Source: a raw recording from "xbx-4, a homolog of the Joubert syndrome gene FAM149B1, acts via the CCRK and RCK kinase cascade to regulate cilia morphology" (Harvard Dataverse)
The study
The authors film GFP-tagged XBX-4, the worm homolog of the Joubert syndrome protein FAM149B1, in sensory cilia of live wild-type and dyf-18 mutant C. elegans. DYF-18 is the worm's CCRK kinase. Movies were collected for kymographs and particle velocities.

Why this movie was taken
It is one of several recordings of amphid cilia, in the head, of a dyf-18 mutant. The deposit includes both recordings used for kymographs and ones filed as not moving or discarded; which this is, is not stated, so movement should not be assumed. Grey is XBX-4::GFP, expressed from the xbx-4 promoter (promoter and tag order inferred from the file name); dendrites and tissue autofluorescence may also appear. Single plane, one channel (488 nm), 0.133 µm per pixel, 512 x 512 px; 180 frames 0.302 s apart, 0 to 54.1 s, each the mean of three raw frames. Gamma 0.5, smoothed, no bleach correction; bright spots may clip. No stimulus is recorded; age, immobilisation and orientation are unknown. The stack was probably motion-aligned, so shifting black edges and whole-image jumps or rotations can be artefacts.

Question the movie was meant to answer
How is XBX-4::GFP distributed in amphid cilia without normal DYF-18, and does any of it move along them?

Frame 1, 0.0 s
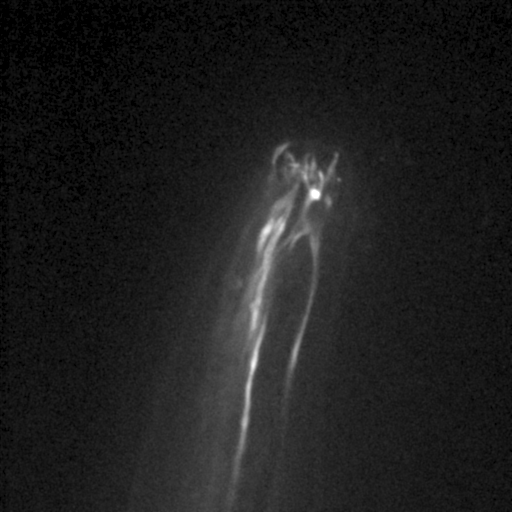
Amphid sensory neurons send dendrites forward along the head to the nose, where each ends in a cilium built on a microtubule axoneme. Intraflagellar transport (IFT) normally builds and maintains these cilia: kinesin-2 motors carry IFT trains toward the tip, and dynein-2 returns them. In other studies, the CCRK kinase DYF-18 acts with the MAK-like kinase DYF-5 to restrain cilium length and keep IFT and axonemal microtubules organised. This recording asks where XBX-4 sits, and whether it travels, when DYF-18 is defective.

In this mutant, XBX-4::GFP fills long stretches of dendrite as well as structures near the nose, so loss of DYF-18 does not abolish its expression or its entry into dendrites. One strong bundle and a thinner process run forward; the bundle broadens into bright swellings near its end, probably distal dendrites and ciliary bases. Beyond these, fainter extensions and fine, curved filaments at the nose are probably cilia, though overlap prevents assigning neurons. One compact, very bright focus just behind the filaments may be a pool at a ciliary base or an aggregate; autofluorescence is also possible. Uneven signal along the dendrites could reflect local accumulation, overlapping processes or focus. A single frame cannot reveal transport, and without wild type, I cannot call this distribution abnormal.

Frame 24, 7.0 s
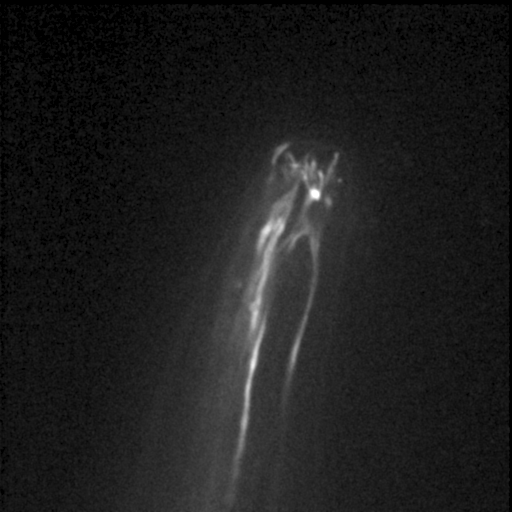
XBX-4::GFP keeps its overall distribution for these 7 s, but dim material probably moves forward along one filament. The dendrite bundle, its forward swellings, the thinner process and the nose filaments hold their shape, and the compact focus stays put without splitting. A single passing IFT train would have moved on, so this focus is more likely a retained pool, an aggregate or an autofluorescent body. The uneven dendritic patches persist too, which fits anchored protein, slow turnover or overlapping processes better than travelling packets.

Along the filament that curves forward from the focus, on the side away from the bundle, faint brightness fluctuations advance toward the nose at roughly 0.6 µm/s, with no matching backward flow. In wild-type cilia, anterograde IFT runs at about 0.75 µm/s in the middle segment and 1.2 to 1.3 µm/s in the distal segment (PMC3112216), so slow kinesin-2 trains are a plausible carrier. The motor is not labelled, and the fluctuations are too dim to follow by eye. All structures also lose a few percent of their signal, most simply by bleaching rather than XBX-4 leaving the cilia.

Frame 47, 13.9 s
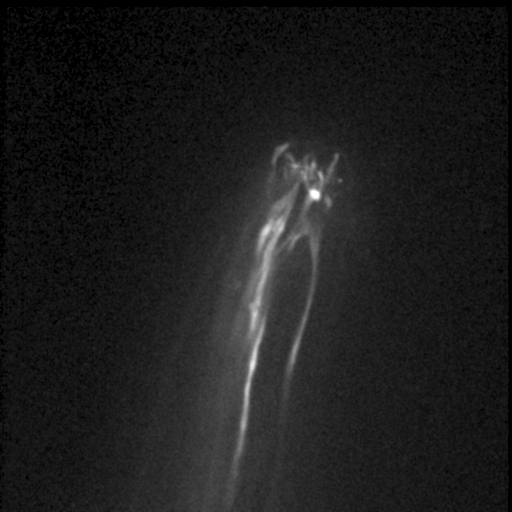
XBX-4::GFP remains in a stable distribution, with no resolvable net redistribution between dendrites and cilia from 7.0 to 13.9 s. The nose filaments keep their layout, the compact focus behind them stays in place, and the bright patches along the dendrites stay where they were. In other work, motor-driven cargo in these neurons often travels near 1 µm/s, so a bright packet could have shifted several micrometres in this time. The patches are therefore unlikely to be packets in sustained transport.

A steady pattern need not mean immobile protein. Soluble XBX-4 could diffuse through the dendrite while brightness simply follows local thickness or overlap. The filament curving forward from the focus still carries a faint forward drift of brightness at roughly the earlier speed, though over these 7 s alone it is only slightly clearer than chance. Brightness in the other nose filaments shows no consistent direction. The mutant therefore shows retained XBX-4 pools together with weak evidence for movement in one cilium-like process. Slight differences in the faint filaments and the rear of the thinner process are small enough to be focus or bleaching.

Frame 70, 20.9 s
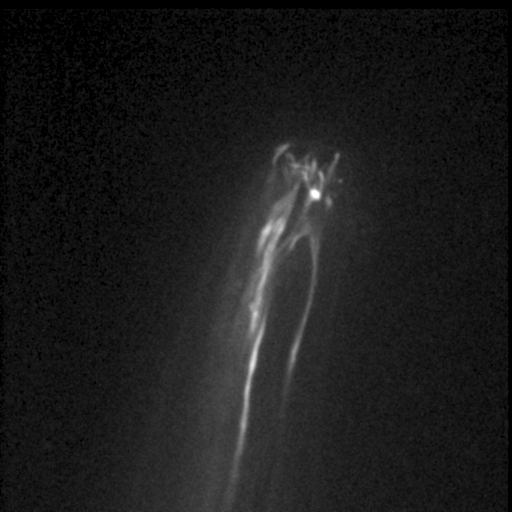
XBX-4::GFP again stays where it was from 13.9 to 20.9 s. The nose filaments, the compact focus and the dendritic swellings keep their positions, and no packet can be followed along a filament or dendrite. The dim forward flow seen earlier in the filament leaving the focus cannot be separated from noise in these 7 s, so it either weakens or falls below what this signal can show. After nearly 21 s, the mutant still holds most of its visible XBX-4 in a steady distribution, either bound in place or exchanging with no net change.

The dendrites, swellings, nose filaments and focus have all dimmed gradually, and none gains signal in return, so bleaching, with some slow drift of focus, explains this better than forward delivery of XBX-4. The focus dims too: its centre is clipped, but its saturated area is shrinking as its edges fade. It is therefore not truly constant, and its persistence cannot show whether the protein there turns over. A small dim patch beside the dendrite bundle also loses contrast faster than the neurons dim, as expected if it lies near the edge of the focal plane.

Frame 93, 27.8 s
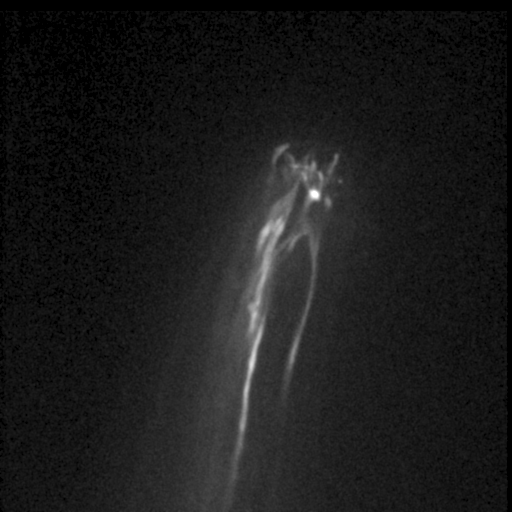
XBX-4::GFP probably moves forward within one cilium-like filament from 20.9 to 27.8 s, while the rest of the mutant's XBX-4 keeps its distribution. Along the filament curving forward from the compact focus, alternating faint bright and dim bands advance toward the nose at about 0.6 µm/s over some 3 µm. One dim band can be traced from about 23 to 28 s. No backward flow is resolved there. The speed fits slow kinesin-2 transport: in other work, anterograde trains driven without OSM-3 run near 0.55 µm/s and wild-type middle-segment trains near 0.77 µm/s (PMC3112216). It does not identify the motor, and each band is only a small fraction of the filament's brightness. Forward movement away from the focus favours a ciliary base or proximal cilium there, though overlap in depth is possible.

The other nose filaments, the compact focus and the dendritic swellings keep their arrangement, with no packet to follow. A shift of about 0.1 µm carries the labelled structures together, as expected from head motion or imperfect alignment. The thinner process dims evenly with its rear end, which fits bleaching. Amphid dendrites continue back to their cell bodies, so its faded rear probably leaves the focal plane rather than marking a true boundary of XBX-4.

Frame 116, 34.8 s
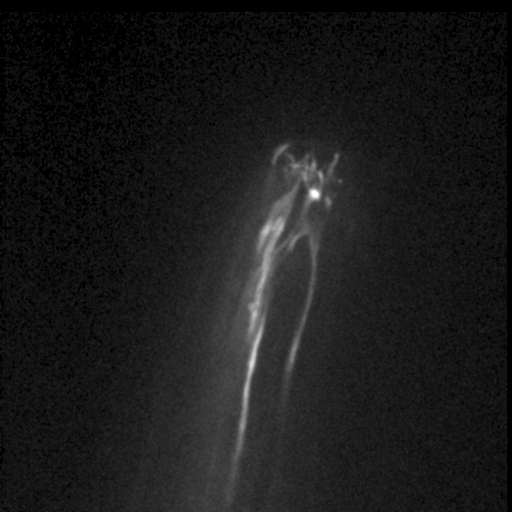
XBX-4::GFP continues to drift forward faintly along one filament from 27.8 to 34.8 s, within an otherwise steady distribution. In the filament curving forward from the compact focus, dim fluctuations again advance toward the nose at about 0.6 µm/s without a resolvable return flow. Backward trains could be missed if they are dimmer or faster. The other nose filaments, the focus and the forward dendritic swellings keep their positions, and no packet can be followed in them. A regular stream of trains at a similar speed, each adding about a tenth of a filament's brightness, should have been detectable there. Dimmer, irregular or closely spaced trains could still be hidden, especially where cilia overlap.

The thinner process keeps its faint continuation behind the brighter stretch, at nearly the same relative brightness as before. This supports the reading that the dendrite carries on toward its cell body outside the focal plane, and that XBX-4 is not being emptied forward. Slow dimming continues across the dendrites, focus and filaments with no gain elsewhere, most simply from bleaching and slight defocus.

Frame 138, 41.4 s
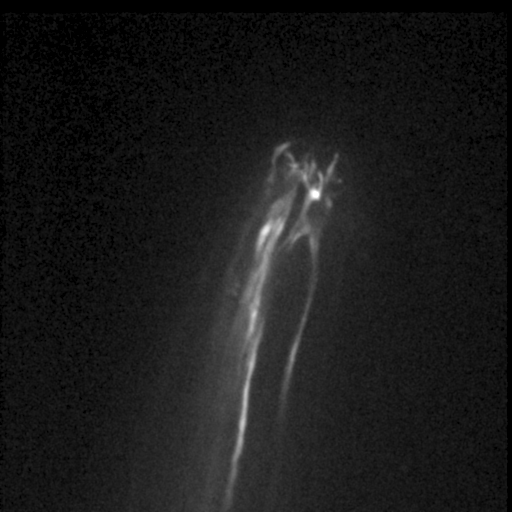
The worm's head probably shifted slightly in depth near the end of this interval, changing which parts of its neurons are in focus. XBX-4::GFP holds its earlier pattern until about 40.8 s, still with a dim forward drift at about 0.6 µm/s in the filament curving from the compact focus. By 41.4 s, the dendrite bundle separates into finer strands, one forward swelling and the focus brighten, a faint process and a small patch appear beside the bundle, and the outer nose filaments gain contrast. The central nose filaments and the forward stretch of the thinner process dim at the same moment. Gains and losses span separate neurons within about half a second, so a small muscle twitch or focus drift explains them better than XBX-4 transport, which would advance along individual processes.

The new view shows filaments converging on the compact focus, with a process running back from it toward the forked end of the thinner dendrite. Together with forward movement in one of those filaments, this favours a ciliary-base pool over an unrelated autofluorescent body, although an aggregate or overlap in depth could create the same appearance. The focus itself stays put. Brightness differences across this shift cannot be read as XBX-4 gain or loss.

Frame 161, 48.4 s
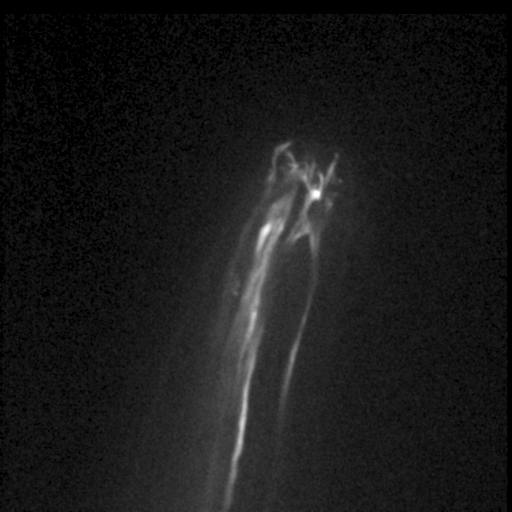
XBX-4::GFP settles into a steady distribution after the shift in depth, which supports reading that step as a change of focal plane rather than a burst of transport. The shift finishes within the first half second or so: the forward swelling brightens further while the central nose filaments and the forward part of the thinner process dim, and then all structures fade only slowly. The swelling, the forked process and the compact focus stay in place. A faint forward drift remains in the filament curving from the focus, but in this short stretch it is only slightly clearer than chance.

A faint process beside the main bundle becomes easier to trace, running back from the hooked filament at the nose to a small, dim patch that also stays put. It is probably another sensory dendrite leading into its own cilium, though overlap could make separate processes look joined. It clears along much of its length at once, together with the patch and the swelling, so the end of the same focus change explains it better than XBX-4 filling the neuron. The patch was already faintly visible early in the recording, so it is not new material. The compact focus loses a few percent of its signal, as do the swelling and dendrites, so bleaching is likelier than release into cilia.

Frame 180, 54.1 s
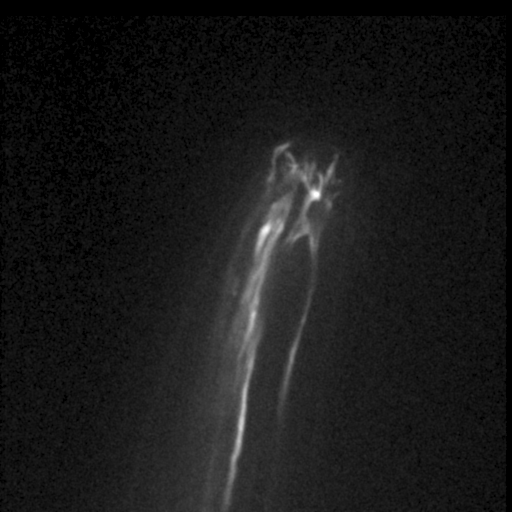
XBX-4::GFP ends the recording in the same steady distribution, with no visible net movement between dendrites and cilia from 48.4 to 54.1 s. The nose filaments, compact focus, forked process and forward dendritic swellings hold their places. The faint process beside the bundle and its small patch become a little less distinct, without any gain nearer the nose, so slight defocus or bleaching is likelier than transport. The filament curving forward from the focus still shows a weak forward bias, near the limit of what these few seconds can resolve.

Over 54 s, XBX-4 in this dyf-18 mutant occupies dendrites and probably cilia and their bases, so these neurons can still deliver it to the nose without normal DYF-18. In one cilium-like filament, dim XBX-4 fluctuations run forward at about 0.6 µm/s for much of the recording, so some anterograde movement probably survives as well. Backward movement, and transport in the other filaments, is neither shown nor excluded. What keeps the bright pools in place is unresolved: binding, aggregation or balanced exchange could all do so. Whether losing DYF-18 changed XBX-4 placement or movement needs several matched wild-type heads with single cilia resolved.

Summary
Amphid neurons extend dendrites to the nose, where each ends in a cilium. In other work, kinesin-2 carries IFT trains toward the ciliary tip, dynein-2 returns them, and DYF-18 helps organise this traffic and limit cilium length. In this dyf-18 mutant, XBX-4::GFP occupies a dendrite bundle with bright swellings and a tapering forward fan, a thinner forked process, filaments at the nose that are probably cilia, and a compact focus behind them. This distribution holds until 40.8 s, while every structure slowly dims. Within it, dim fluctuations probably move forward at about 0.6 µm/s along one filament leaving the focus, most clearly from 21 to 35 s. Between 41.1 and 42.0 s the bundle resolves into finer strands, one swelling brightens, a faint neighbouring process appears and other structures dim. Because separate neurons change almost together, a small depth shift of the head explains this better than transport. From 42 to 54.1 s the pattern is steady again. No structure gains as the focus fades, so bleaching or defocus is likelier than release. Lasting pools could be bound protein or protein in balanced exchange.

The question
The movie answers this partly. For distribution, XBX-4::GFP lies in dendrites and probably in cilia and their bases; the frames from 41.4 s best show filaments converging on the compact focus. Normal DYF-18 is therefore not strictly needed for XBX-4 to reach the nose, though overlap prevents assigning signal to single neurons or compartments without a cilium or base marker. Two wild-type recordings also show XBX-4 in dendrites and forward swellings, so those features are not peculiar to the mutant. For movement, no bright packet can be followed by eye, but one filament carries a faint forward flow, near the speed of slow anterograde IFT in other work (0.55 to 0.77 µm/s, PMC3112216). No return flow is resolved. Other filaments give no clear movement; a regular stream of trains each adding about a tenth of local brightness should have been detected. Wild-type movement was too unclear, with overlapping cilia, to say whether losing DYF-18 changes it.

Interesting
1. One compact focus, about 1.4 µm across, outshines every other structure; filaments and a backward process meet there, and dim XBX-4 probably moves forward along one of them. This favours a pool at a ciliary base, but an aggregate is possible. Confidence is moderate that it belongs to a neuron, low on the cause. A transition-zone marker, photobleaching and an unlabelled control would test this.

2. The brightest swellings of the bundle lie about 8 µm behind the point where the forward fan converges. That distance and taper suggest ciliary bases with the amphid channel cilia ahead of them, rather than swellings far from any cilium. XBX-4 there could be a reserve awaiting ciliary entry, overexpression or simply overlapping thick endings. Confidence is moderate on the anatomy, low on the meaning. Endogenous tagging, a transition-zone marker and a volume-filling marker would separate these.

3. One nose filament is hooked and others splay or curve. They could be deformed cilia, since DYF-18 shapes simple and complex cilia in other work (PMC9391949), or naturally curved or branched cilia of particular head neurons; in wild-type worms some amphid cilia spread out into the lips (PMC3965213). Confidence is low. Cell-specific membrane and tubulin markers, imaged in depth in both genotypes, would test this.

